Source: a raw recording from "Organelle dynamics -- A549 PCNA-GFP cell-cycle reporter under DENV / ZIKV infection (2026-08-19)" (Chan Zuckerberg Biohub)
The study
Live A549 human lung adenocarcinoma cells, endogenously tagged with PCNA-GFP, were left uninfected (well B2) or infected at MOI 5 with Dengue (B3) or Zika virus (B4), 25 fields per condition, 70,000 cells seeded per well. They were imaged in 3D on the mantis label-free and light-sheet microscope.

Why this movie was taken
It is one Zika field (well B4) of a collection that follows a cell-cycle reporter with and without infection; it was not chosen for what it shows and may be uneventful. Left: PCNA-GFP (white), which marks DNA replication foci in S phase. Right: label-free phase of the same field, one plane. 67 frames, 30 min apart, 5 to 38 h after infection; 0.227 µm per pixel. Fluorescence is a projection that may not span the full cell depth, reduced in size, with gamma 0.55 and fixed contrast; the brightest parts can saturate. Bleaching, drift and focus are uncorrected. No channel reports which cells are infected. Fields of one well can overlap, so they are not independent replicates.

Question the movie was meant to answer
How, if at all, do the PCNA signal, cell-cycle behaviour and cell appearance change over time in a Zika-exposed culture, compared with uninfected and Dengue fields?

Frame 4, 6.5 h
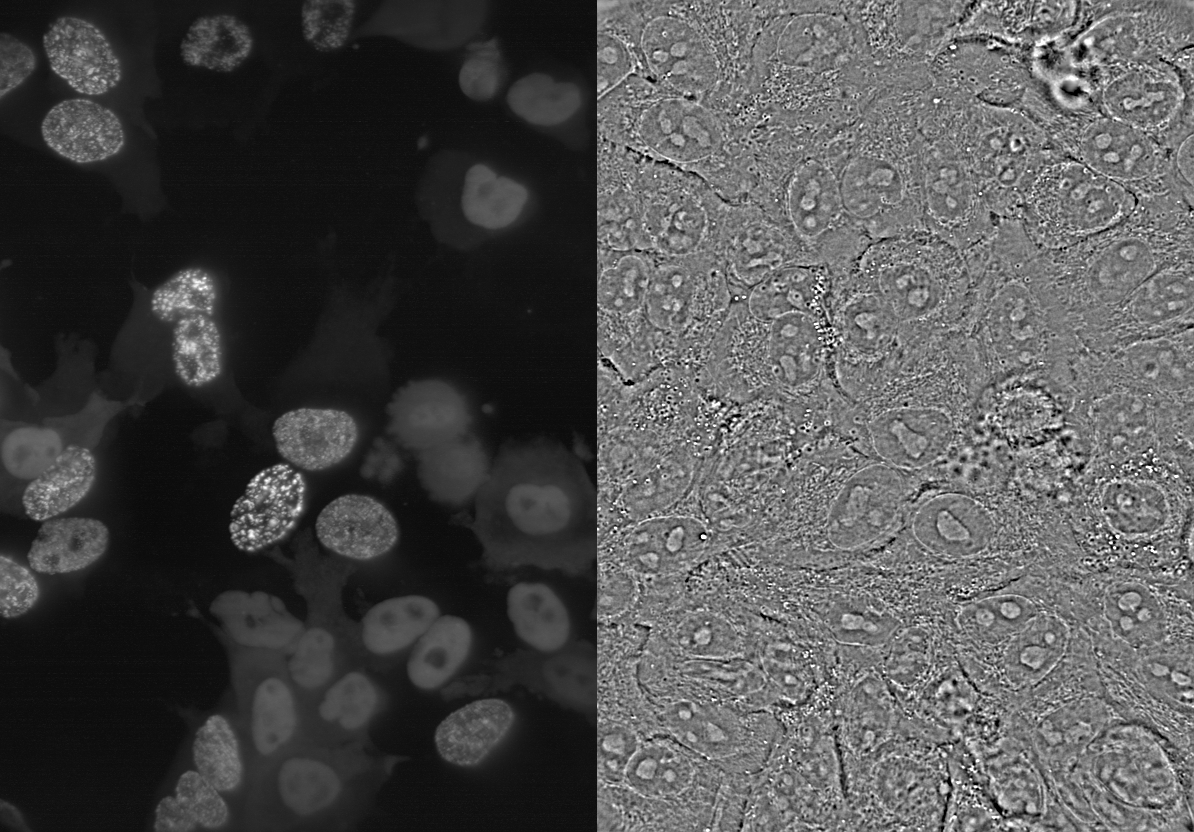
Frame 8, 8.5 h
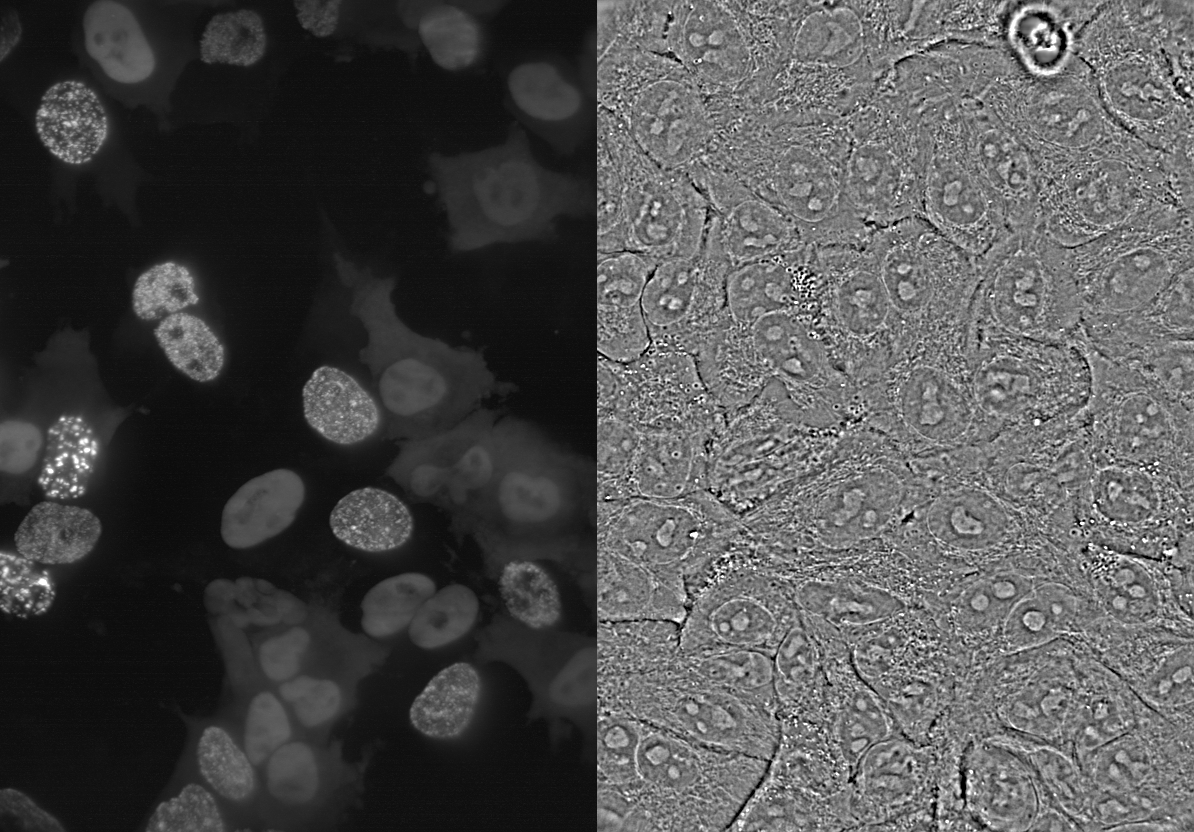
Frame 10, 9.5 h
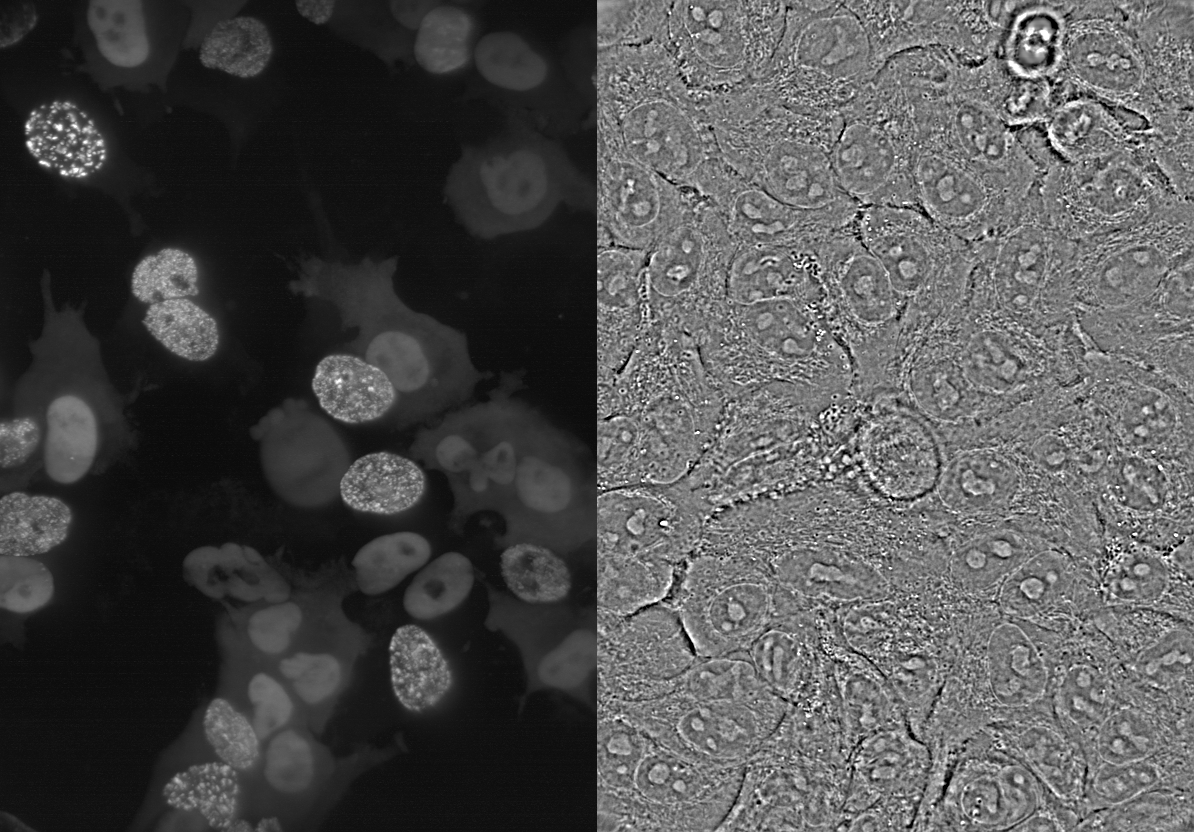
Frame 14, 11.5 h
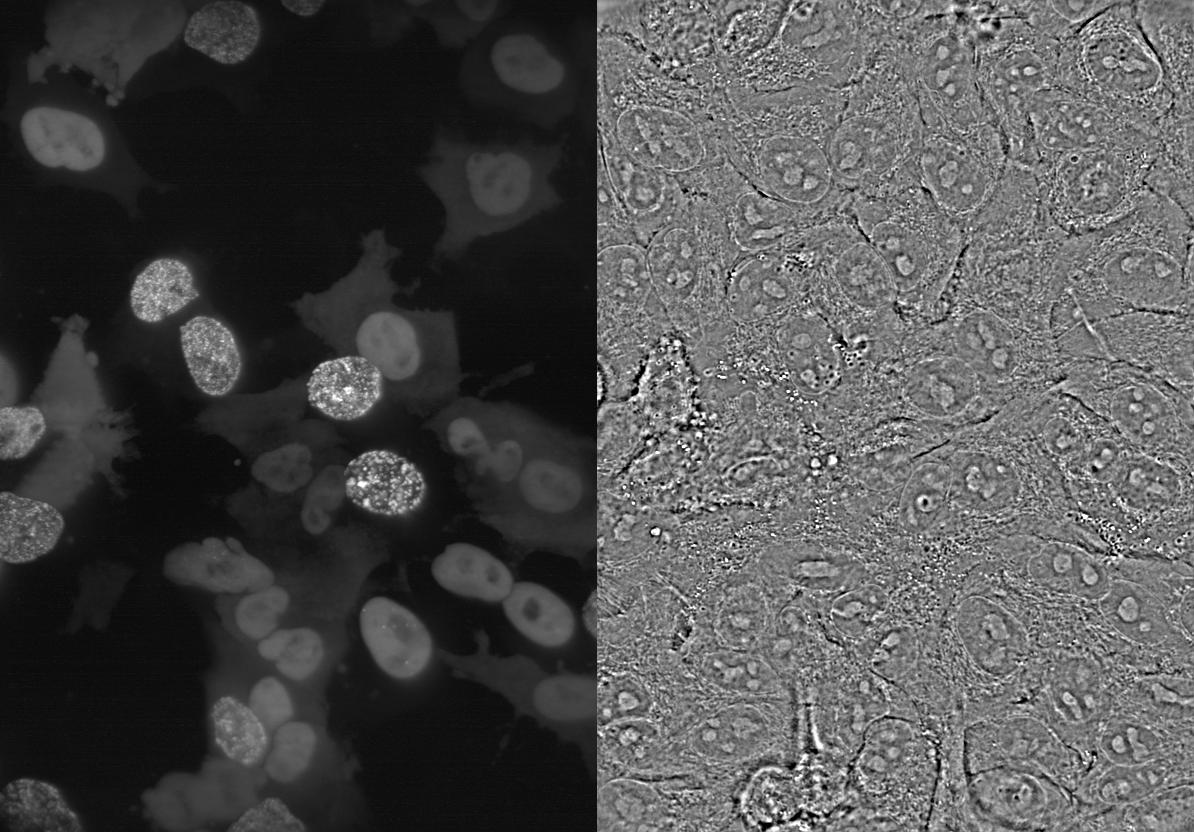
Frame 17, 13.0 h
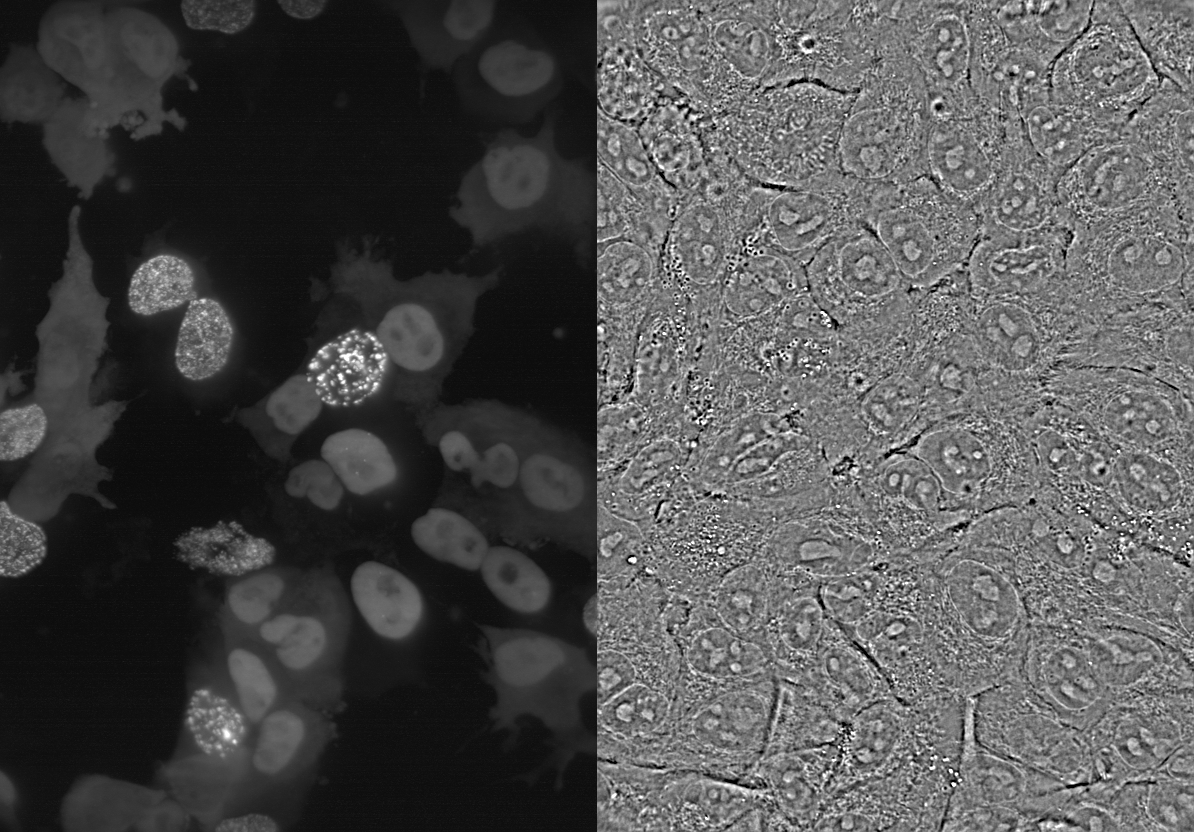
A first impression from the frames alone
Cells born during the movie seem to spend 20 h or more in G1, which could explain the late loss of S-phase nuclei. Followed across the sheets, the nucleus right of centre that loads PCNA foci at 34 h appears to be the upper daughter of the 6.5 h division. It stays smooth for about 27 h while its folded sister dies near 25 h. The left nucleus that enters S at 32 h is probably a daughter of the 11.0 h left-edge division, a G1 of about 21 h, though that track is less certain. I saw no other tagged daughter born in the movie enter S. The fall from about a dozen focal nuclei to two may therefore be the starting S-phase cohort dividing into daughters that linger in G1, not S phase being blocked. Inherited replication damage, p21 or innate signalling, crowding or infection could each lengthen G1. The link between tracks is my inference.

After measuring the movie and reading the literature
Newborn cells' waits before DNA copying vary widely
In one Zika-exposed field, two newborn cells waited 21 and 27 hours before copying their DNA and others never did, but one waited only about 8 hours and an uninfected cell waited more than 30, so the long waits are real but not shown to be caused by the virus.

What cannot be tested here comes first: no channel marks infected cells, each condition is one well, and the confluent main field has no uninfected match. Cause is therefore open.

Both named lineages are real. The right-hand nucleus, born at 6.5 h, stayed smooth until foci appeared at 34 h, a G1 of about 27.5 h; its folded sister broke up at 25-26 h. The left nucleus, a less certain track for the first reader, runs unbroken from division at 10.5-11 h to S entry at 32 h, about 21 h.

The statement that no other daughter entered S is wrong. A top-left cell divided at about 10.5-11 h and its right daughter loaded foci at 18.5 h, a G1 of 7.5-8 h; the mitosis is partly beyond the edge, so a small doubt remains. Counting the four readable early divisions, 5 of 6 followable daughters stayed smooth for 20 h or more and 1 of 6 did not.

The comparison cuts both ways. In uninfected fields 5 of 5 early daughters entered S within 20 h, which favours something unusual in the main field. Yet one sparse uninfected nucleus stayed pre-S for more than 30 h, uninfected sisters also split their decisions, and 2 of 2 readable daughters in another Zika field entered S after about 4.5 h. These groups are small, contain sisters and were chosen by eye.

The fraction of focal nuclei falls steeply in the three exposed fields, to 0.04-0.06, but it also falls in two of three uninfected fields, to 0.23-0.30, and rises in the third. Late debris and imperfect segmentation affect these values. Many starting S nuclei finish replication and several divide, so weak re-entry is a reasonable partial explanation; death and edge losses also contribute.

Projection and focus could shift a foci onset by a frame and hide crowded nuclei, but not hide foci for 20 h, because neighbours stay crisp in the same frames.

Long, unequal G1 with split sisters is well described in uninfected cells by live PCNA and quiescence reporters (PMC5364389, PMC8703172). G1 arrest is reported for a related flavivirus (PMC5966567, abstract only). What remains is a correct pair of lineages, an overstated rule, and a question the archive's own lineage graphs could settle with density matching and an infection marker.

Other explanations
1. Infection lengthens G1 or blocks entry (about 30% as contributor). For: the steepest late S falls are in the 3 of 3 exposed fields; 1 of 6 versus 5 of 5 early daughters entering within 20 h. Against: 2 of 2 Zika 0019 daughters entered at about 4.5 h, though early after infection; 2 of 3 uninfected fields also fall; no infection marker; one well per condition.
2. Crowding (about 40% as contributor). For: main field confluent, uninfected sparse. Against: less dense Zika 0019 also falls; an 8 h G1 occurs in the main field.
3. Death or detachment removes would-be S cells (about 50% as contributor to the S fall). For: A's sister dies, debris rises late. Against: several smooth nuclei survive to the end.
4. Inherited replication damage or p21: untestable here.
5. Wrong tracks (under 5% for A, about 5% for B; about 10% for C): checked by galleries.
6. Imaging. Projection not spanning full depth, gamma or focus could hide faint early foci and shift onset by a frame or so, and overlap makes clumps unreadable; it could not hide foci for 20 h, since neighbouring S nuclei stay crisp in the same frames. Reading only still sheets did produce the error of missing C.

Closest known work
Nearest, PMC5364389 (opened in passages): endogenous PCNA live tracking in RPE1. Same: birth-to-S times; 21% of G1 cells arrest (G1 over 600 min), one sister arrests while the other cycles in 14% (9 of 64) of mitoses, linked to inherited S-phase damage and p21. Differs: RPE1, uninfected, with p21/53BP1 reporters.
PMC8703172 (opened in passages): spontaneous quiescence and asynchronous sisters in 3T3 and PC3; G0 length highly variable, sister gaps over 20 h with Gas6. Differs: FUCCI/p27 reporters, no virus.
PMC5464964 (opened in passages): endogenous PCNA as an all-phase reporter. Differs: no infection.
PMC5966567 (abstract only): Japanese encephalitis virus, a related flavivirus, induces G1 arrest and activates CHK2.
PMC3360651 (abstract only): RSV matrix protein causes G1 arrest in A549.
Left as new: only the setting, a handful of A549 lineages in a Zika-exposed well; no new phenomenon.

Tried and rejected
Automatic segmentation for absolute counts: misses bright nuclei in sparse fields and counts debris, so used for trends only. My first reading that S falls in no uninfected field: rejected once counts were turned into fractions; 2 of 3 fall, less far. Texture spikes in track A at frames 10-11 and 16-17 as S entry: rejected, neighbouring nucleus. Lower-left nucleus at 28.5 h as a firm short G1: unresolved clump. Lower-right S entries at frames 28 and 34: present near the start, birth not seen, lower bounds only. Centre daughters of the frame-10 and frame-22 divisions: one fragments, the rest are too dim and crowded to count. Third early division in Zika 0019 (frame 3): daughters lost or leave the view before S, not counted.

